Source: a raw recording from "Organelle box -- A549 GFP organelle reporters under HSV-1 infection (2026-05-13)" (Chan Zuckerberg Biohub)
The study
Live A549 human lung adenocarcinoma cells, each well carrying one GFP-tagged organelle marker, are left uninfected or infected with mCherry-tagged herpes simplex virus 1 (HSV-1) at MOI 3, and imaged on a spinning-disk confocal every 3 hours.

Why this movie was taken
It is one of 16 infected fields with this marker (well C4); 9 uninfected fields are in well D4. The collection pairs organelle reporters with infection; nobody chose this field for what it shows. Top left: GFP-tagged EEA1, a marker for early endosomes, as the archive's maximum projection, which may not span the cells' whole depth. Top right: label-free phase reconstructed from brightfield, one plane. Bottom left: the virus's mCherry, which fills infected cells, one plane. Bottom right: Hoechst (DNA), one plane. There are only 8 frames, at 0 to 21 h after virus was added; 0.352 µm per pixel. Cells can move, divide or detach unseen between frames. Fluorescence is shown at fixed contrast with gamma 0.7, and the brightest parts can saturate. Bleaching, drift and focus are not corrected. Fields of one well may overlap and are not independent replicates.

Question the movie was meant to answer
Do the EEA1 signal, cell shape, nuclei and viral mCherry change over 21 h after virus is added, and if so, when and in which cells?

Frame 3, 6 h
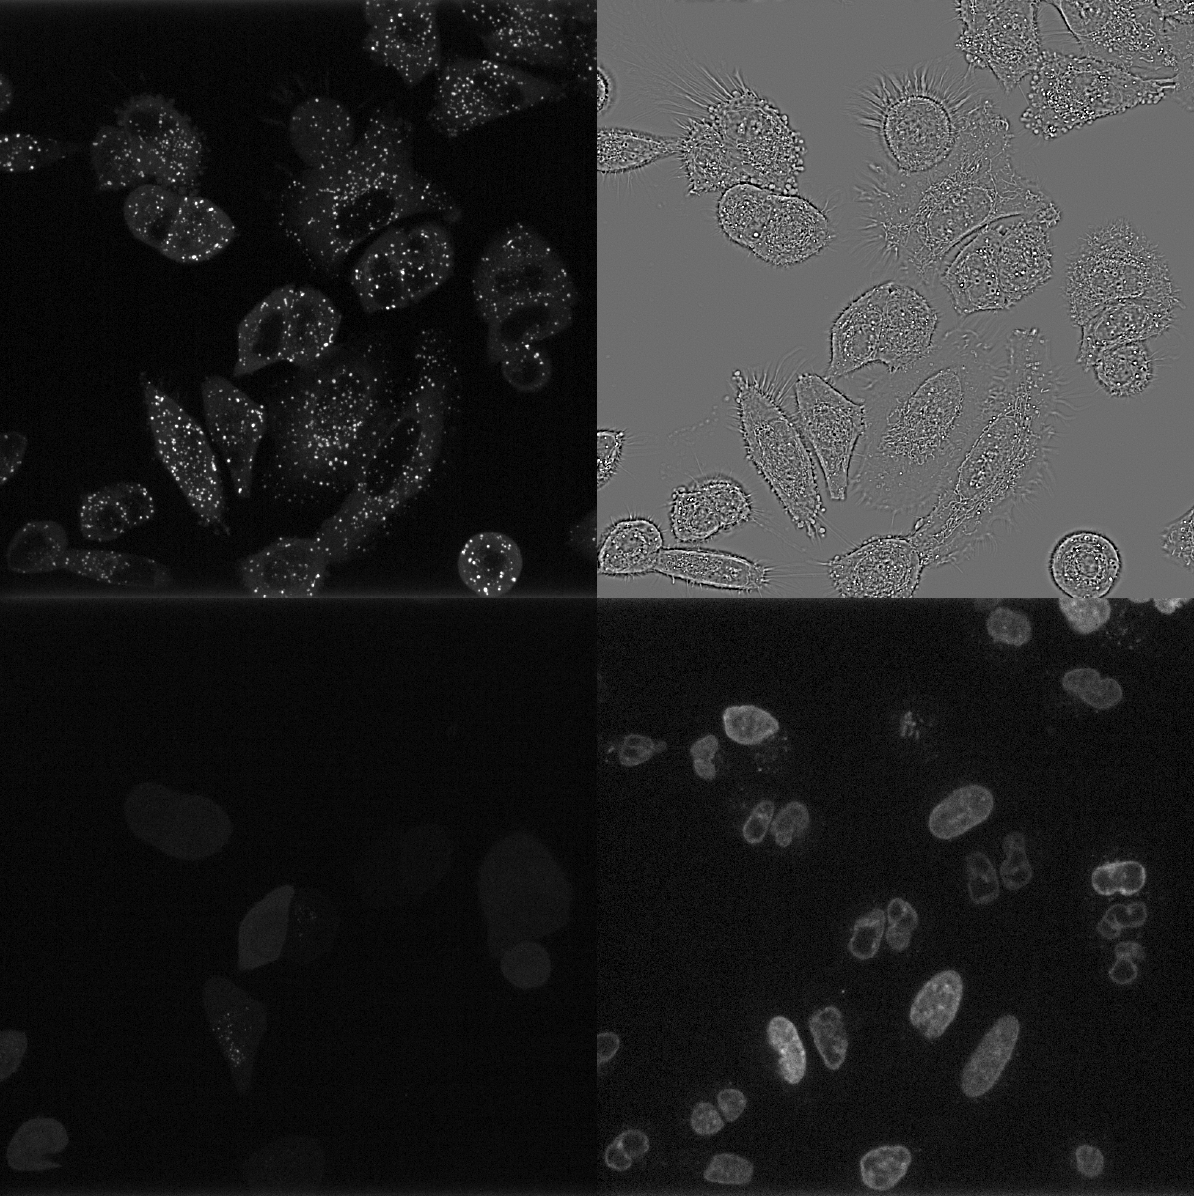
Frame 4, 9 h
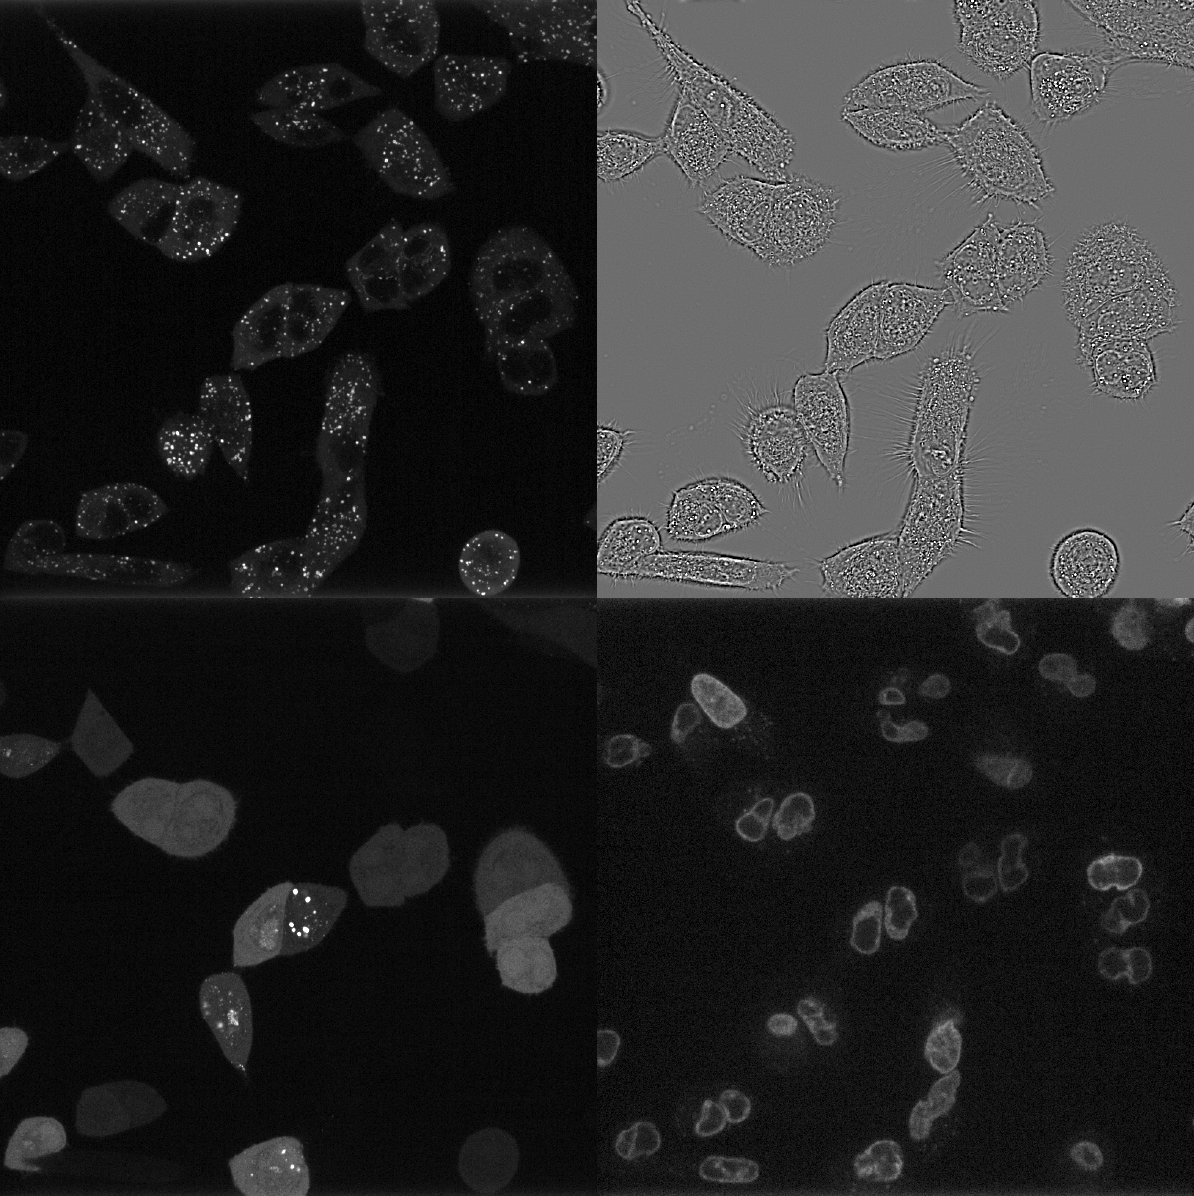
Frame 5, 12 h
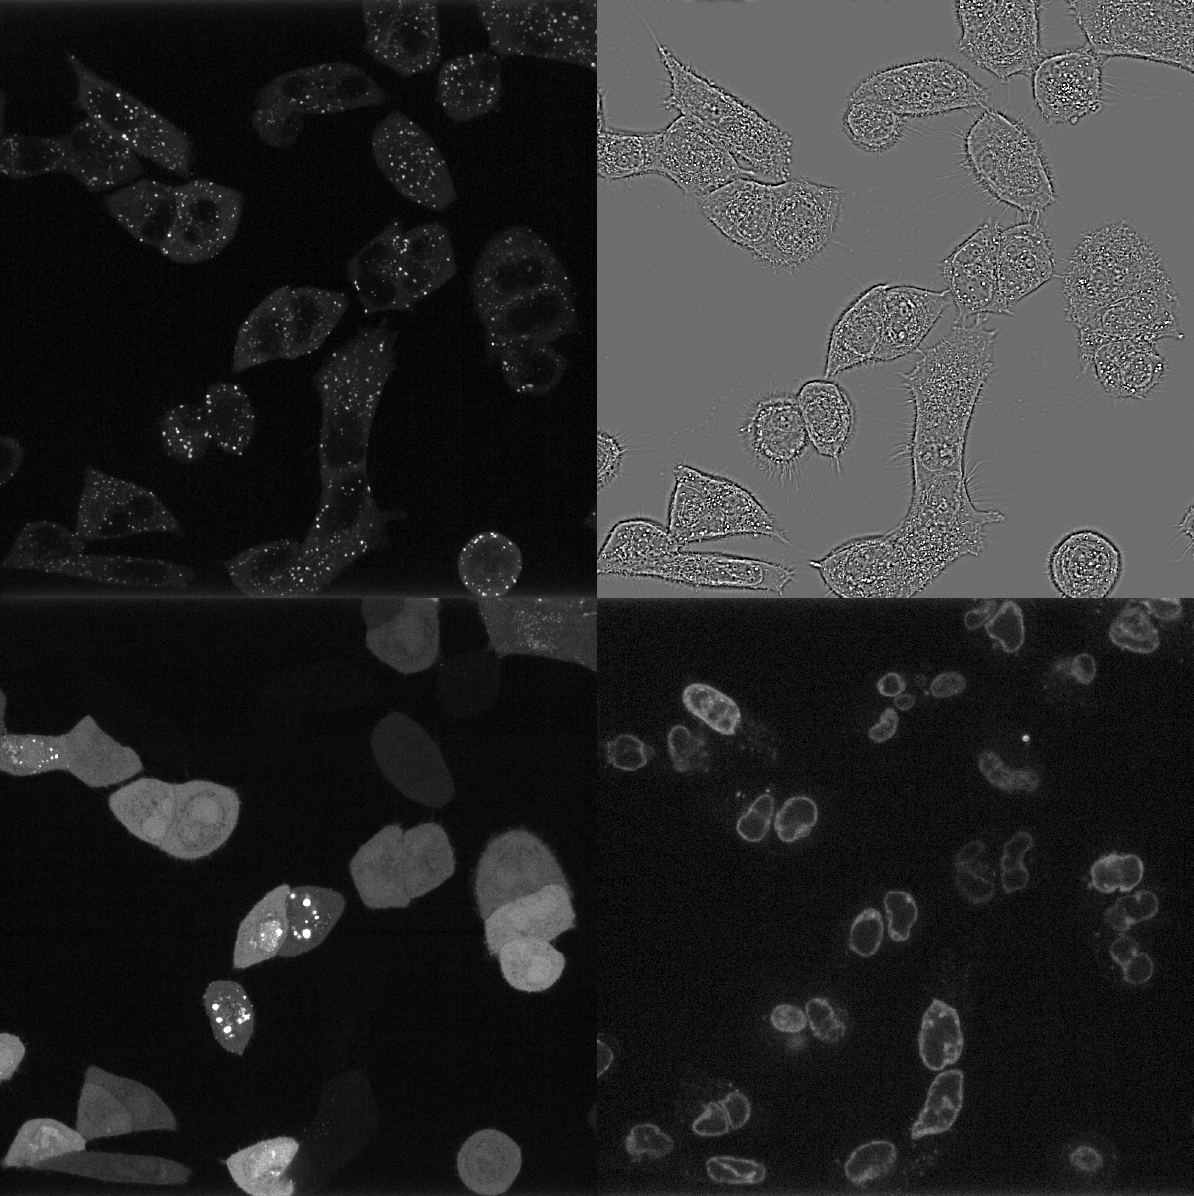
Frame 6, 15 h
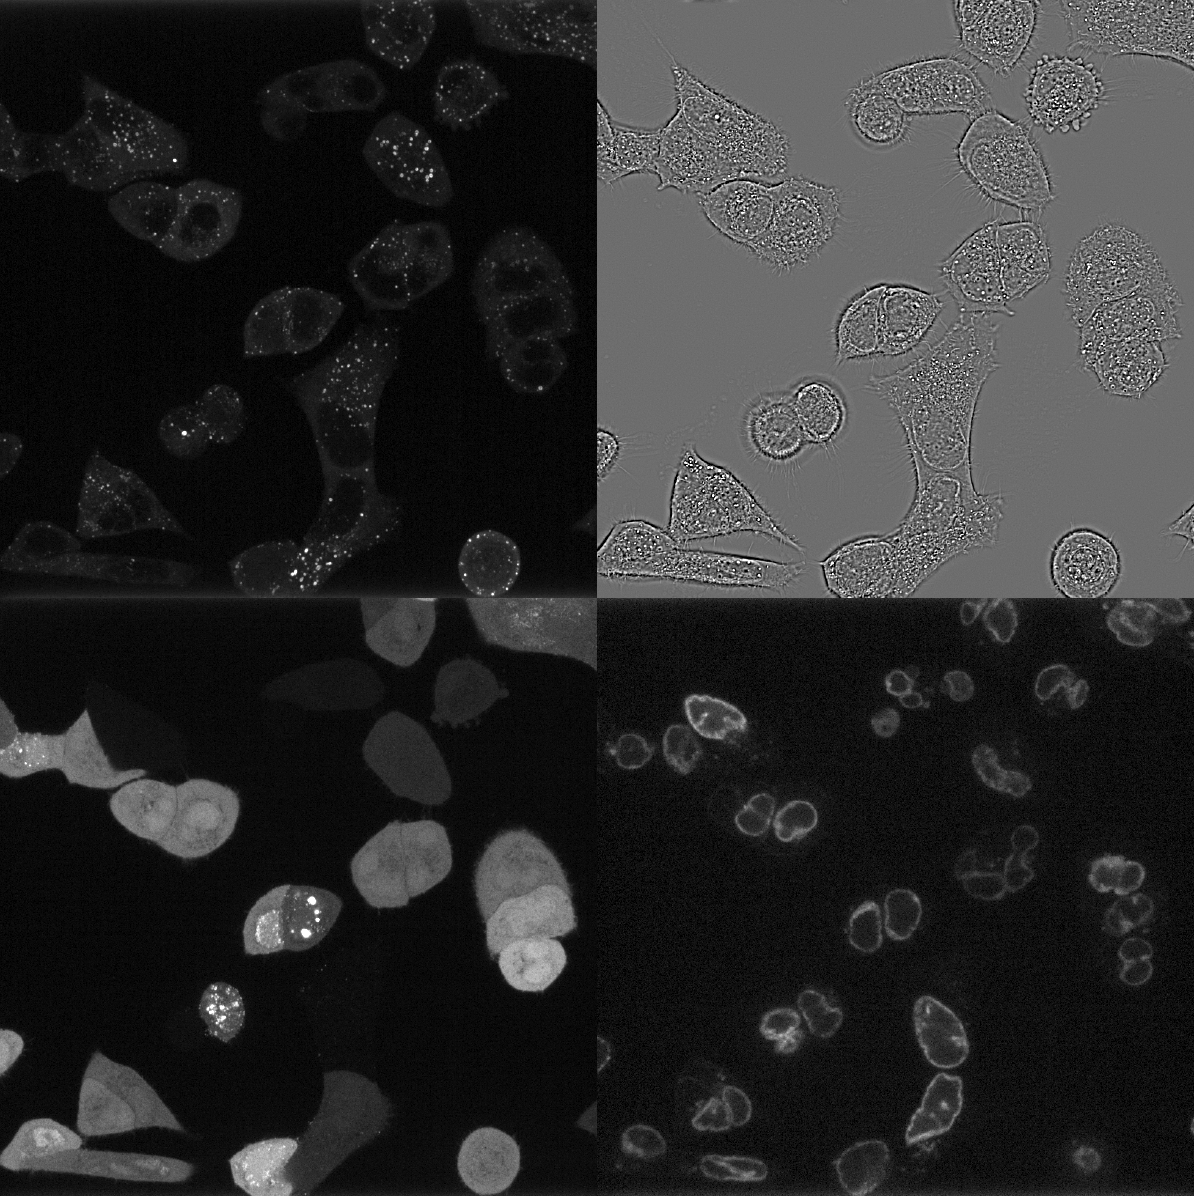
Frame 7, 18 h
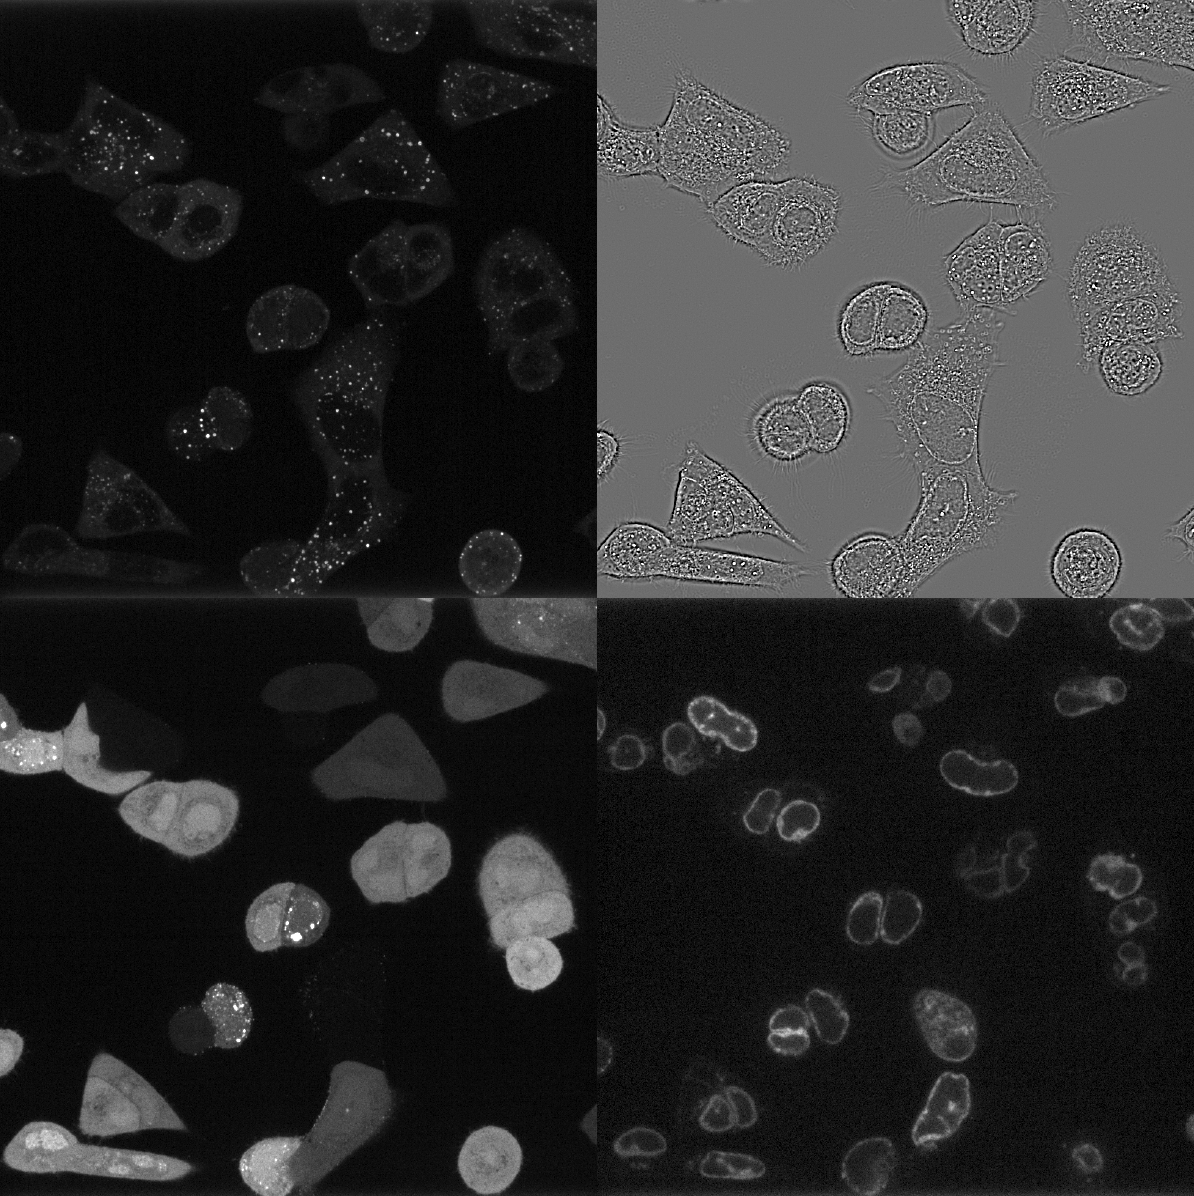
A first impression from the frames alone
Neighbouring infected cells take two different forms of viral mCherry, focal or diffuse with nuclear filling. Seen: from 6 h the right central cell has discrete foci over weak diffuse signal, while its touching partner becomes diffusely bright with mCherry filling the nuclear hollow by 9 h. Each keeps its general form for most of the movie, and most other cells are diffuse. Cytoplasmic background is lower in the focal cells than in many diffuse cells, so high concentration alone does not explain the foci. Inference: different viral genomes (a mixed stock, recombinants or partial tag loss), a different number of incoming genomes, or host nuclear state could set the form early.

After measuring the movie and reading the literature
Virus marker clumps in some nuclei, spreads elsewhere
In one herpes-infected well, about 7 of 89 outlined cell regions gather the virus's red marker into bright clumps while most spread it evenly, but intermediates exist, the cause is untested, and clumps of tagged viral protein in infected nuclei are already known.

First, what is missing: the tests that would decide the cause (the construct, plaque-purified virus, capsid and Hsc70 stains) cannot be run on these movies. Only pattern is shown.

What is seen. Two touching infected cells handle viral mCherry differently. In the right one, 5-9 discrete bodies are present from 6 to 21 h, 34 of 38 foci-timepoints within the hand-fitted nucleus; they hold up to 37% of its signal, against at most 3% in its partner. At 12 h in four fields of one well, 7 of 89 regions were strongly focal, 15 weakly and 67 not, stable to threshold (6-8 strong); segmentation splits one focal cell and hides another. One of the four fields had no strong region. Six of six followed focal cells kept puncta to 21 h. The uninfected field has none.

What speaks against the reader's version. The forms are graded, not two classes. The 'diffuse' partner has small nuclear foci at 9-15 h, and nuclear filling is slight at 9 h (ratio 1.08). Within focal cells, large nuclear bodies give way to small puncta in two cells viewed closely. 'Focal cells are dimmer' holds for the pair at 9-12 h but is not significant in the population, where whole-region mean even leans the other way.

Could the data handling produce it? Red is one plane, so bodies above or below it are missed: the 67 'none' is an upper bound, and late changes may be focus or rounding. Saturation underestimates the foci. Gamma and fixed contrast cannot create them, since the neighbour in the same frame lacks them. GFP is a projection, so the lack of EEA1 overlap is a coarse control. Automatic masks placed fewer than half of all detected foci in nuclei; those masks failed on hollow nuclei, but I limit the nuclear claim to cells inspected by hand.

Explanation, inferred. Nuclear aggregates of tagged capsid protein (nearest paper PMC3432071) lead at ~45%. Small puncta outside bright cells rise late in 4 of 4 infected fields, with 1 in eight uninfected frames, compatible with labelled particles or with debris. Capture of mCherry in protein quality-control bodies (~25%) and a mixed or recombined stock (~20%) remain open; most cells lacking foci, and the record's 'fills infected cells', weigh against a simple capsid fusion.

Decision. A real, graded and changing contrast in a minority of cells of one well; cause not determined. What is left as new is small: this archive's mCherry virus is not always an even fill, a caution for users.

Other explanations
1. Mixed or recombined stock (cell-filling plus fusion mCherry; intermediates co-infected): ~20% as the main cause. For: touching cells differ from the first visible frame; 0 of 6 followed focal cells became smooth; recombination changed localisation in 12% of clones of a fluorescent HSV-1. Against: graded values without two classes, and the diffuse partner gains and loses nuclear foci, which one virus also explains. Tests needed: plaque purification and sequencing; neither can be run here.
2. Soluble mCherry captured in VICE domains or newly synthesised protein domains: ~25%. For: early intranuclear foci in HSV-1, shown with a misfolded GFP model and new protein; needs no fusion and agrees with 'fills infected cells'. Against: folded mCherry is not a known client; does not itself explain isolated puncta outside cells. Test needed: Hsc70 stain.
3. Expression level alone: ~5%. Median diffuse signal 0.089 strong vs 0.135 none (p=0.23), but whole-region mean is higher in strong regions (0.172 vs 0.118, p=0.72): neither supports the first reader's claim that focal cells are dimmer in general, nor level dependence; n=7 and regions are not independent.
4. Optical or display artefact: ~2% for the foci themselves; single-plane sampling can still miss foci in cells scored 'none'.
Incoming genome number and host nuclear state: untested, ~3% unassigned.

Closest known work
Nearest, PMC3432071 (opened): FP-tagged VP26 HSV-1 gives nuclear aggregates in a growing fraction of cells, classed none/single/grainy/aggregate. Same: nuclear bright bodies from 6 h, cell-to-cell variation, cytoplasmic dots. Differs: known capsid fusion, fixed Vero/RPE cells, no cell-filling signal. Left as new: only that this archive's undescribed mCherry virus shows a similar mixture in live A549 cells.
PMC4664988 (passages opened): review; aggregates as dead-end capsid protein; recombination between FPs changed localisation in 12% of clones. Differs: YFP/CFP with NLS, not mCherry in A549.
PMC3116869 (passages opened): pseudorabies nuclear VP26-mRFP virus plus cell-filling dTomato virus; similar two red patterns, but a deliberate mixture in neurons.
PMC2752995 (passages opened) and PMC5051704 (abstract passage): HSV-1 nuclear protein quality-control/new-protein foci; not a viral mCherry.
PMC5138200 (passages opened): number of HSV-1 genomes expressed per cell; no foci in passages read.
PMC12204162 (search abstract only): HSV-1 nuclear aggregates; not opened.

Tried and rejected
Automatic Hoechst masks for foci in nuclei: failed on hollow nuclei; across fields they put fewer than half of all foci in nuclei at most times (main 12 h 18 of 44; other4 12 h 9 of 39). This goes against a purely nuclear reading; it is unreliable but not fully explained away, since cell-edge false positives and true cytoplasmic puncta both contribute. The nuclear claim is therefore limited to the hand-measured cell and the cells viewed in checks. First segmentation returned nothing, rerun in a check. Two discrete classes: not supported. Level dependence: not significant, underpowered. EEA1 colocalisation: none, but projection against single plane and coarse shifted null. Nuclear-rim pattern in one dim cell: 1 cell, a lead only. Last search refused.

